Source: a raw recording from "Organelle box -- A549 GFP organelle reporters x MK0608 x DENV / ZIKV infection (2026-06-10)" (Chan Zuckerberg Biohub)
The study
Live A549 human lung adenocarcinoma cells carrying a GFP organelle marker and an mCherry virus reporter are imaged with or without dengue or Zika virus, and with MK-0608 (an inhibitor of viral genome replication) or its solvent DMSO.

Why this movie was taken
It is one field of many in a systematic collection, not chosen for what it shows. This is well C1: dengue virus plus DMSO. Companion movies with this marker show uninfected cells with DMSO or MK-0608, and dengue with MK-0608. Top left: GFP-SEC61B (endoplasmic reticulum). Top right: label-free phase, one plane. Bottom left: mCherry pAL40, a dengue infection sensor; from general knowledge, such sensors are anchored in the endoplasmic reticulum and move to the nucleus if cut by the viral protease. Bottom right: merge, GFP green, mCherry magenta. Spinning-disk confocal, 0.352 µm per pixel. Four frames, at 0, 6, 12 and 18 h after the first; filming began a few hours after virus was added, dose not given. Cells can move, divide or detach unseen between frames. GFP is a maximum projection that may not span whole cells. Fluorescence is reduced in size, with gamma 0.7 and fixed contrast; bright parts can saturate. No bleaching, drift or focus correction.

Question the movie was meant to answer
Do the distribution of the sensor, the endoplasmic reticulum marker and the appearance of the cells change over 18 h, and if so, when and in which cells?

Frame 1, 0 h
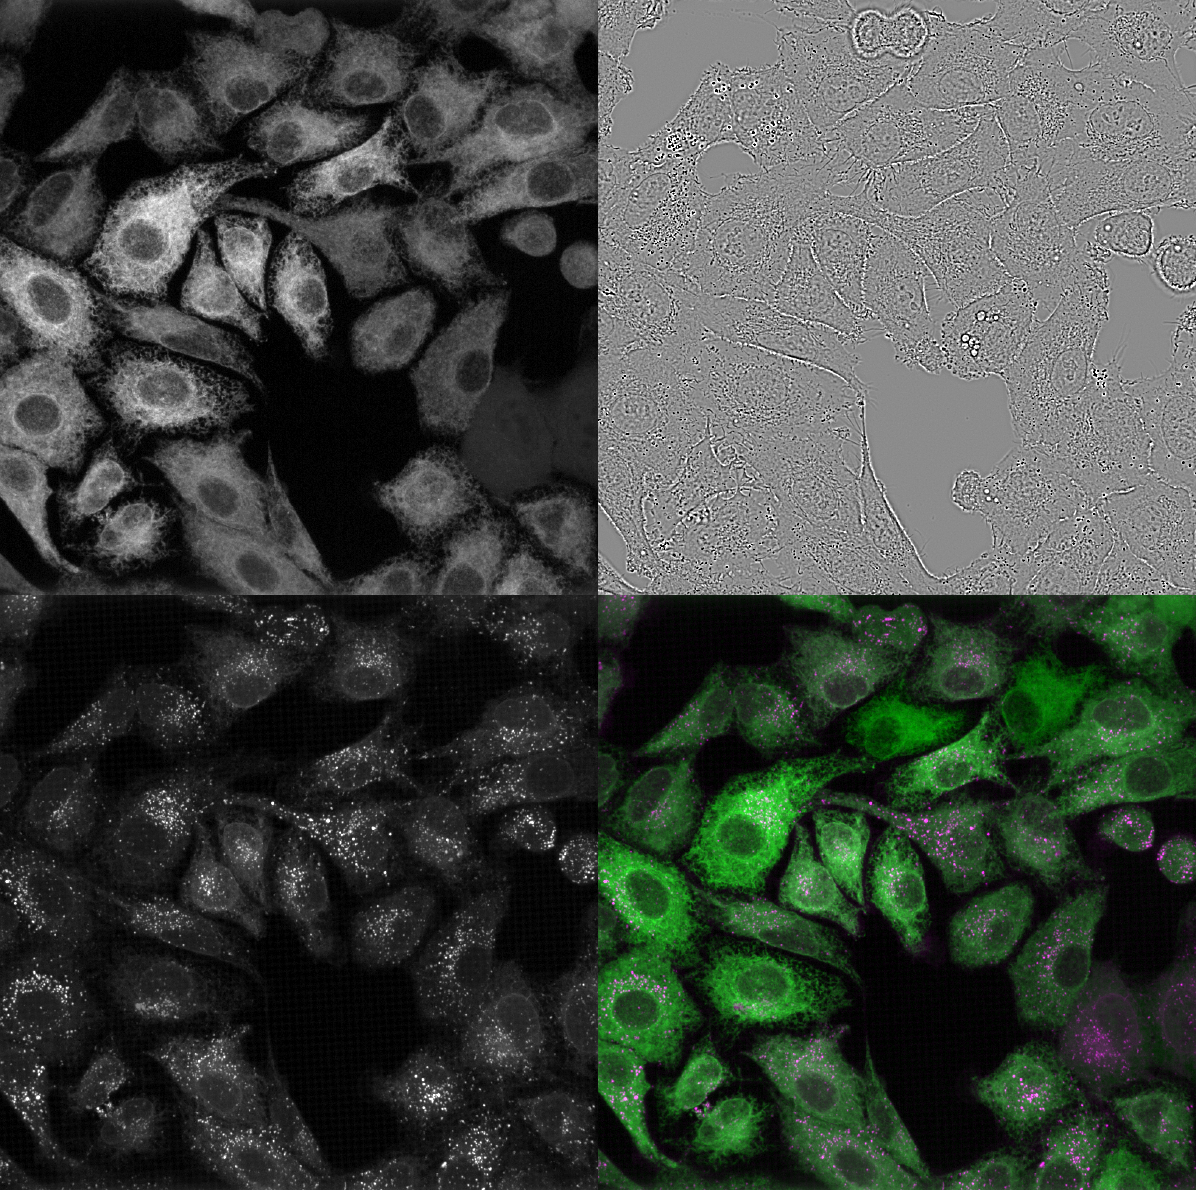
These A549 cells are being asked whether dengue virus has begun making active protease inside them. GFP-SEC61B, a subunit of the channel that feeds new proteins into the endoplasmic reticulum (ER), outlines the membrane where, from other work, dengue translates its polyprotein, cuts it with NS2B-NS3 and builds its replication compartments. The sensor should sit on that same membrane until the protease releases its mCherry part to the nucleus. DMSO leaves genome replication unblocked.

At this first time point no cell shows clear sensor release. Nuclei are darker than, or similar to, the surrounding cytoplasm in mCherry, and a faint reticular signal and nuclear rim fit an ER-anchored pool. Many cells also carry bright sensor puncta, often clustered beside the nucleus; these are probably lysosomes holding acid-resistant mCherry, or aggregates, and are not evidence of cleavage. The ER looks ordinary, dense around the nucleus and thinning into a peripheral network.

Expression varies: two GFP-bright cells have almost no sensor, so they could not report infection, while a few cells have sensor but little GFP. Most cells are spread and attached around open gaps. A rounded, paired cell is probably finishing division, and two rounded cells near another gap could be mitotic or loosening. Virus may already have entered, but nothing here shows it.

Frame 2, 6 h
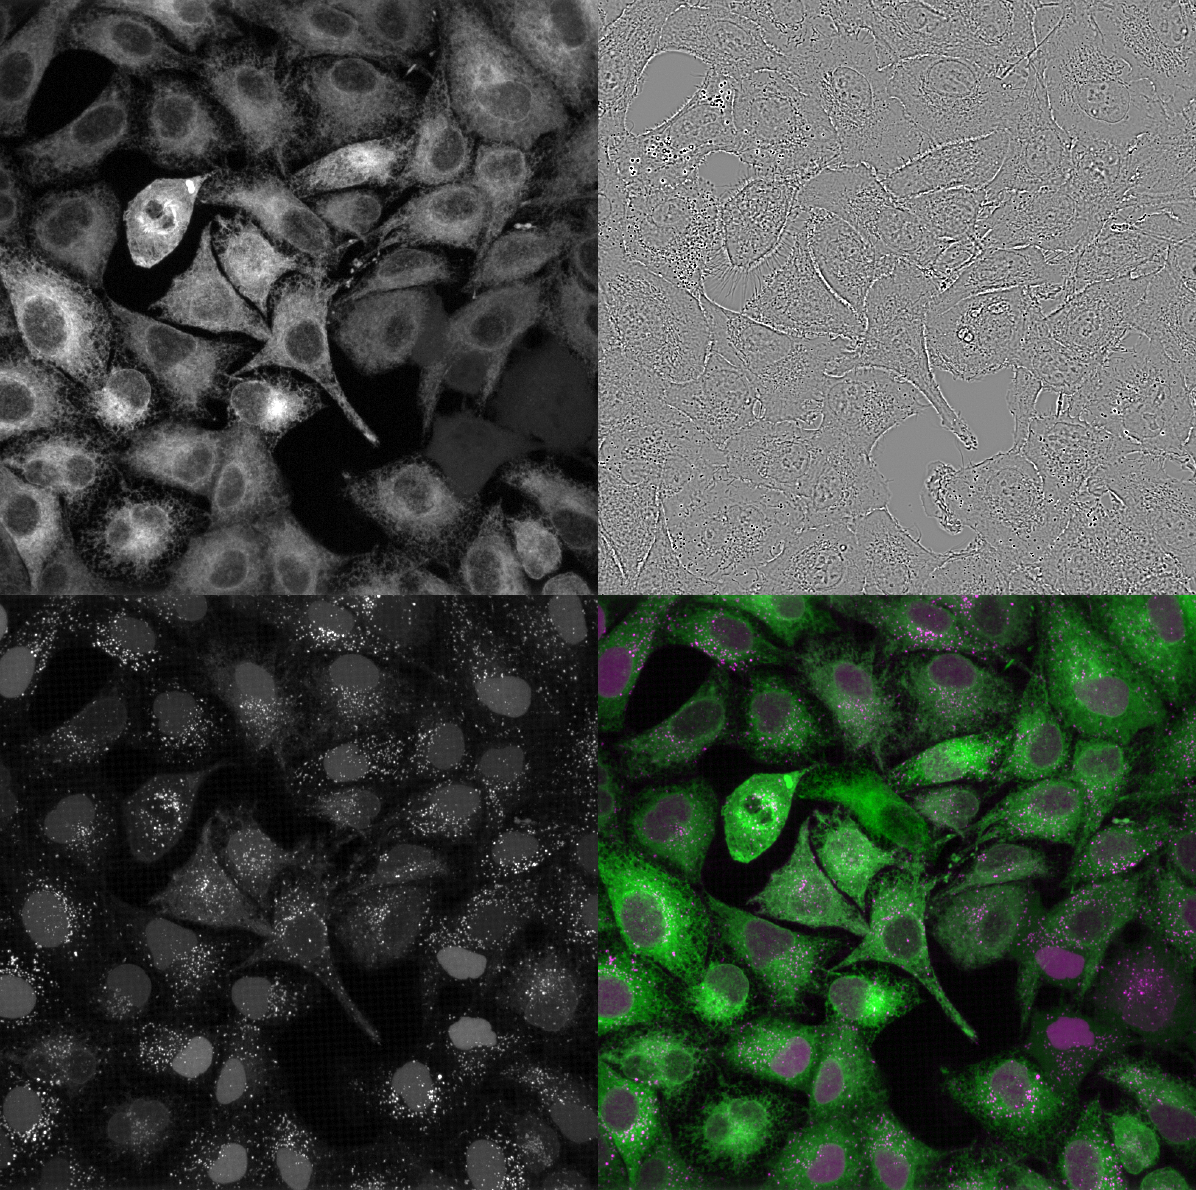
Dengue protease has probably become active in many of these cells within the last 6 h. The sensor's mCherry now fills their nuclei evenly, as expected once NS2B-NS3 cuts it from the ER, which implies that viral RNA has been translated. One uninfected companion field with DMSO and one with MK-0608 show no filled nuclei at this time, which argues against virus-independent cleavage, and two dengue fields with MK-0608 show almost none. Release this early therefore seems to need genome replication as well as virus, probably because replication multiplies the RNA that encodes the protease.

The response is uneven. A cluster of central cells keeps dark or barely filled nuclei despite visible sensor, so they may be uninfected or at an earlier stage. Two of the brightest nuclei belong to cells with little GFP-SEC61B, but a cell with ordinary GFP matches them; brightness also depends on sensor expression, so it does not rank viral load. Puncta persist beside filled nuclei, supporting a separate, uncleaved or degraded pool.

In a few cells with nuclear sensor, the ER has gathered into a dense mass beside the nucleus, possibly virus-driven remodelling, but many other sensor-positive cells keep an ordinary network, so release does not require it. One GFP-bright cell has contracted on fine retraction fibres, with dim sensor throughout and bright ER around a clear central patch. Uninfected fields contain cells like it, so it is more likely dividing than damaged. Cells have meanwhile spread into much of the open space.

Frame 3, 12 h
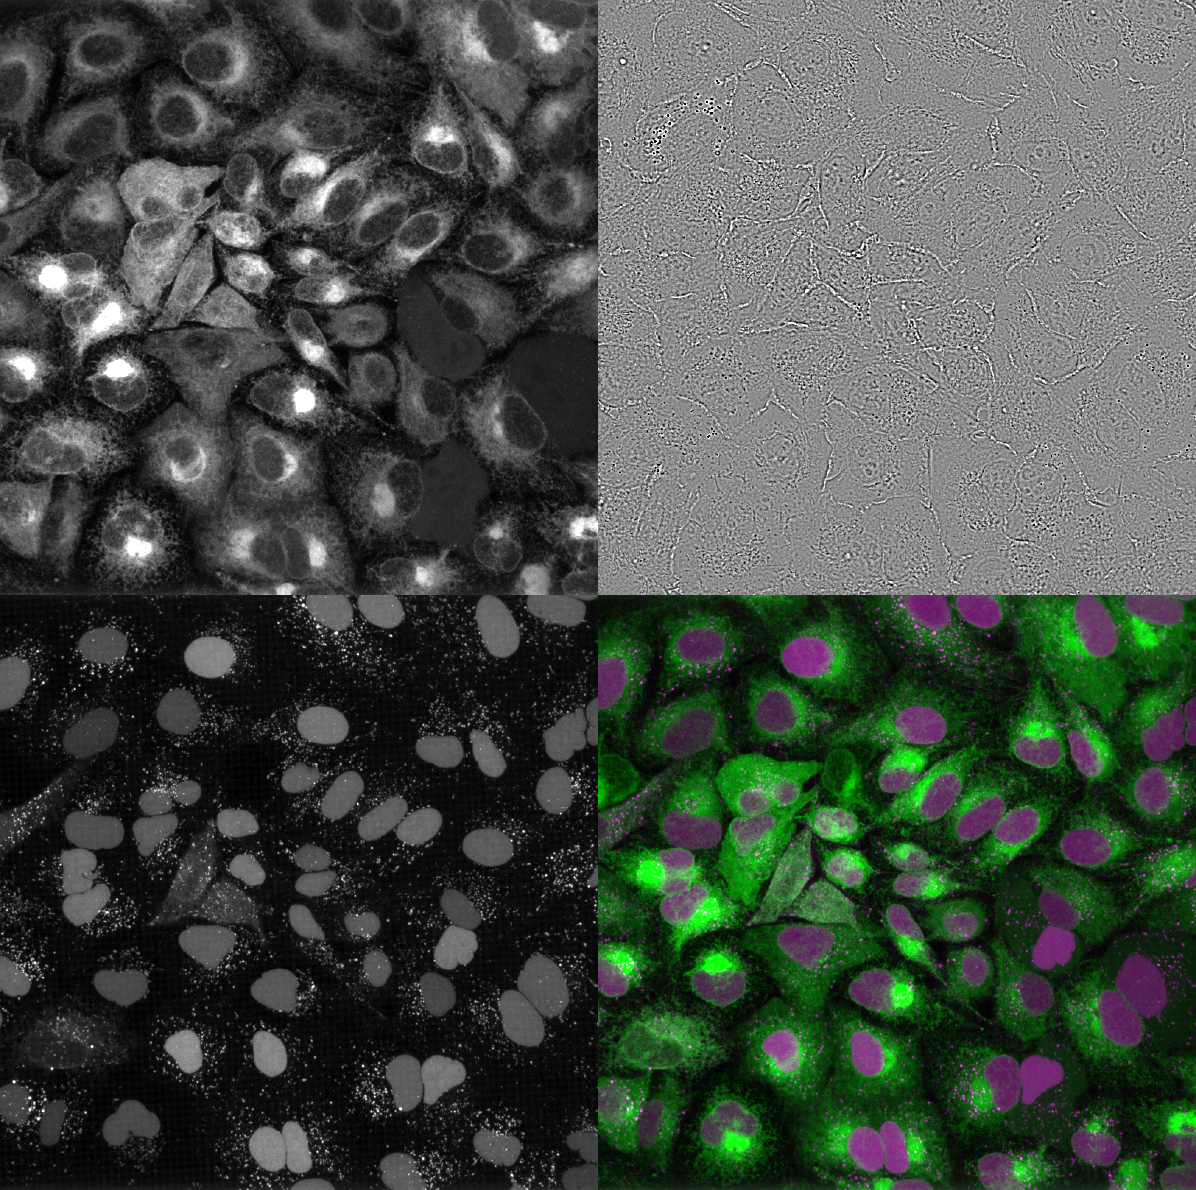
Protease activity has probably spread to nearly the whole field, and the ER is now being reorganised in many of the same cells. Released sensor fills most nuclei, generally brighter than at 6 h, while the diffuse cytoplasmic pool has faded, as expected if NS2B-NS3 keeps cutting the ER-anchored supply. Uninfected fields keep that pool, so bleaching does not explain the loss.

The larger change is in the ER. GFP-SEC61B has condensed into compact masses beside the nucleus, some of them against an indented nucleus, with only a thin network and nuclear rim left outside. These masses, seen in a few cells at 6 h, now mark many, so gathering generally lags sensor release. Dengue replicates in such perinuclear ER compartments in other work [PMC10754076], so they probably contain virus-remodelled membrane, although replication vesicles cannot be resolved here and saturation hides how much marker they hold. Uninfected fields lack comparable dense masses across many cells.

Two small central cells and a broad cell with an open ER network still show no nuclear filling: their sensor follows the ER, including the ER lying over the nucleus in the central pair. None has a mass, strengthening the link to infection. A cell cut off by the field edge also keeps sensor in its cytoplasm. Some sensor-positive cells keep an ordinary network, perhaps at an earlier stage. Cells have closed the gaps, as uninfected cells also largely do, with no widespread detachment.

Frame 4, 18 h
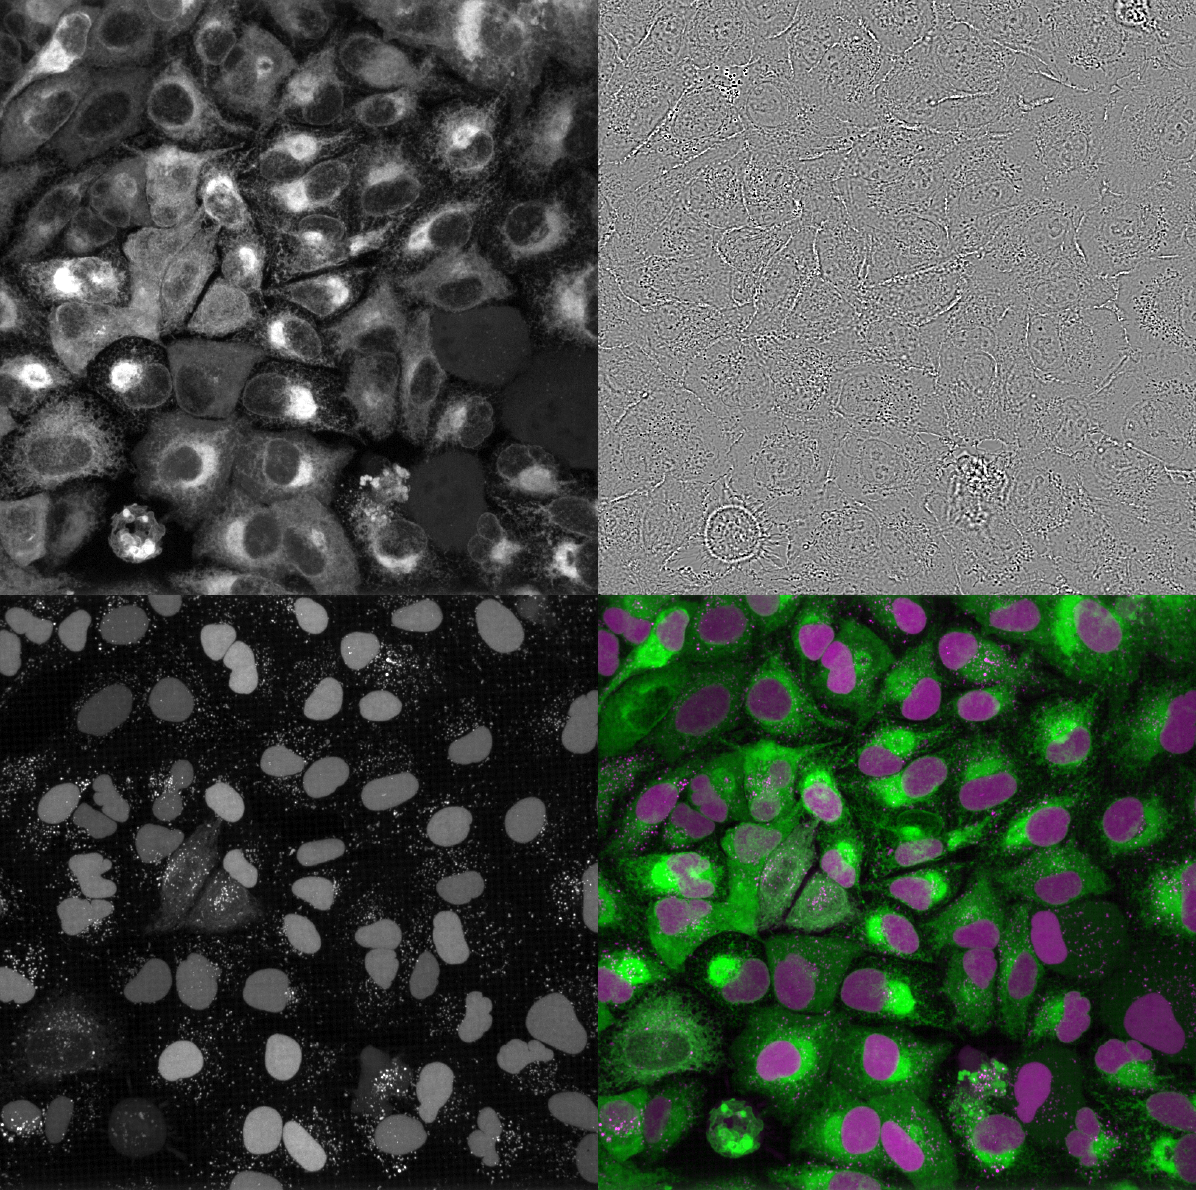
Sensor release is slowing but has not stopped, while the infected cells move into later stages and a few begin to fail. Nearly all nuclei were already filled at 12 h; those that could be matched have brightened by a median of about 9%, a few by more, whereas typical nuclear brightness rose by well over half in the previous interval. Most cells have probably cut much of their available sensor, which says little about how fast virus is replicating.

ER masses persist beside many nuclei, several of which are indented or lobed. Dengue-exposed cells given MK-0608 have about as many irregular nuclei at this time with few dense masses, so pressure from a mass cannot be the only cause. Two small cells beside the central holdouts, whose ER previously spread over their filled nuclei, now appear to have it gathered to one side, supporting release before gathering. The two holdouts and the broad cell with an open network still show no nuclear filling and keep dispersed ER, despite infected neighbours. They may be uninfected, or resisting infection.

One cell's ER has broken into clumps amid granular, blebbed remains, so it is probably dying. Another has rounded on retraction fibres, with clumped ER and dim sensor spread throughout; mitosis or death could explain this. Most cells remain attached.

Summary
Dengue translates its polyprotein at the ER, where NS2B-NS3 helps process it. That protease should also free the sensor's mCherry, which then enters the nucleus. At 0 h no cell showed clear release: the sensor lay in a faint ER-like pool and bright puncta, and GFP-SEC61B marked an ordinary network. By 6 h many nuclei had filled, implying that viral RNA had been translated, while a central cluster lagged and a few cells had gathered ER beside the nucleus. By 12 h nearly all nuclei were filled, the cytoplasmic pool had faded, and dense juxtanuclear ER masses were common, probably virus-remodelled membrane. By 18 h release had slowed, with nuclei brightening only slightly, and the masses persisted. One cell was probably dying and another had rounded, but most stayed attached. Two central cells and one broad cell still showed no nuclear filling. Protease activity therefore generally appeared before obvious ER reorganisation, and both before widespread cell loss.

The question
Largely answered. All three change. The sensor moves to many nuclei between 0 and 6 h and nearly all by 12 h; 18 h adds a median of about 9% to matched nuclei. The ER gathers in a few cells by 6 h and many by 12 h, though some sensor-positive cells keep an ordinary network. Clear damage appears only at 18 h, in one or two cells; closing of the gaps also happens without virus. Another field of this well follows the same course. Two uninfected fields, one with DMSO and one with MK-0608, show neither nuclear filling nor widespread dense ER masses over 18 h, which ties both to virus. In two dengue fields with MK-0608, release is delayed to mostly 12–18 h and ER gathering stays mild, so genome replication speeds release and probably drives the masses, though delay alone could explain their weakness. Six-hour gaps prevent secure tracking or exact timing, and each condition checked comes from a single well.

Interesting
1. The two central holdouts touch each other amid infected neighbours at 12 and 18 h. They could be sisters sharing low receptor levels or an antiviral state, or simply uninfected. Their lack of nuclear filling is clear; the cause is a guess. Frequent imaging for lineage, then staining for viral RNA, NS3 and interferon-induced proteins, would test this.

2. Nuclei beside ER masses are often indented or lobed at 12 and 18 h. The mass, or the vimentin that gathers near the nucleus in dengue infection [PMC12968617], may press on the nucleus. But irregular nuclei are about as common at 18 h with MK-0608, where masses are few, and some uninfected nuclei are lobed too, so confidence in a mass-driven effect is low. Lamin, vimentin and dsRNA staining, and asking whether each dent faces its mass, could test it.

3. MK-0608 separates the two responses: nuclei still fill, late, but most of the ER stays a network. Perhaps protease made from little viral RNA can release the sensor, while ER gathering needs more viral protein. The pattern is fairly clear; the explanation is a guess, since gathering may simply be late. Longer imaging with MK-0608, and NS3 and dsRNA staining at matched nuclear sensor levels, would distinguish these. Sensor puncta, by contrast, become smaller and dimmer by 18 h in uninfected fields as well, so that change is not a sign of infection.

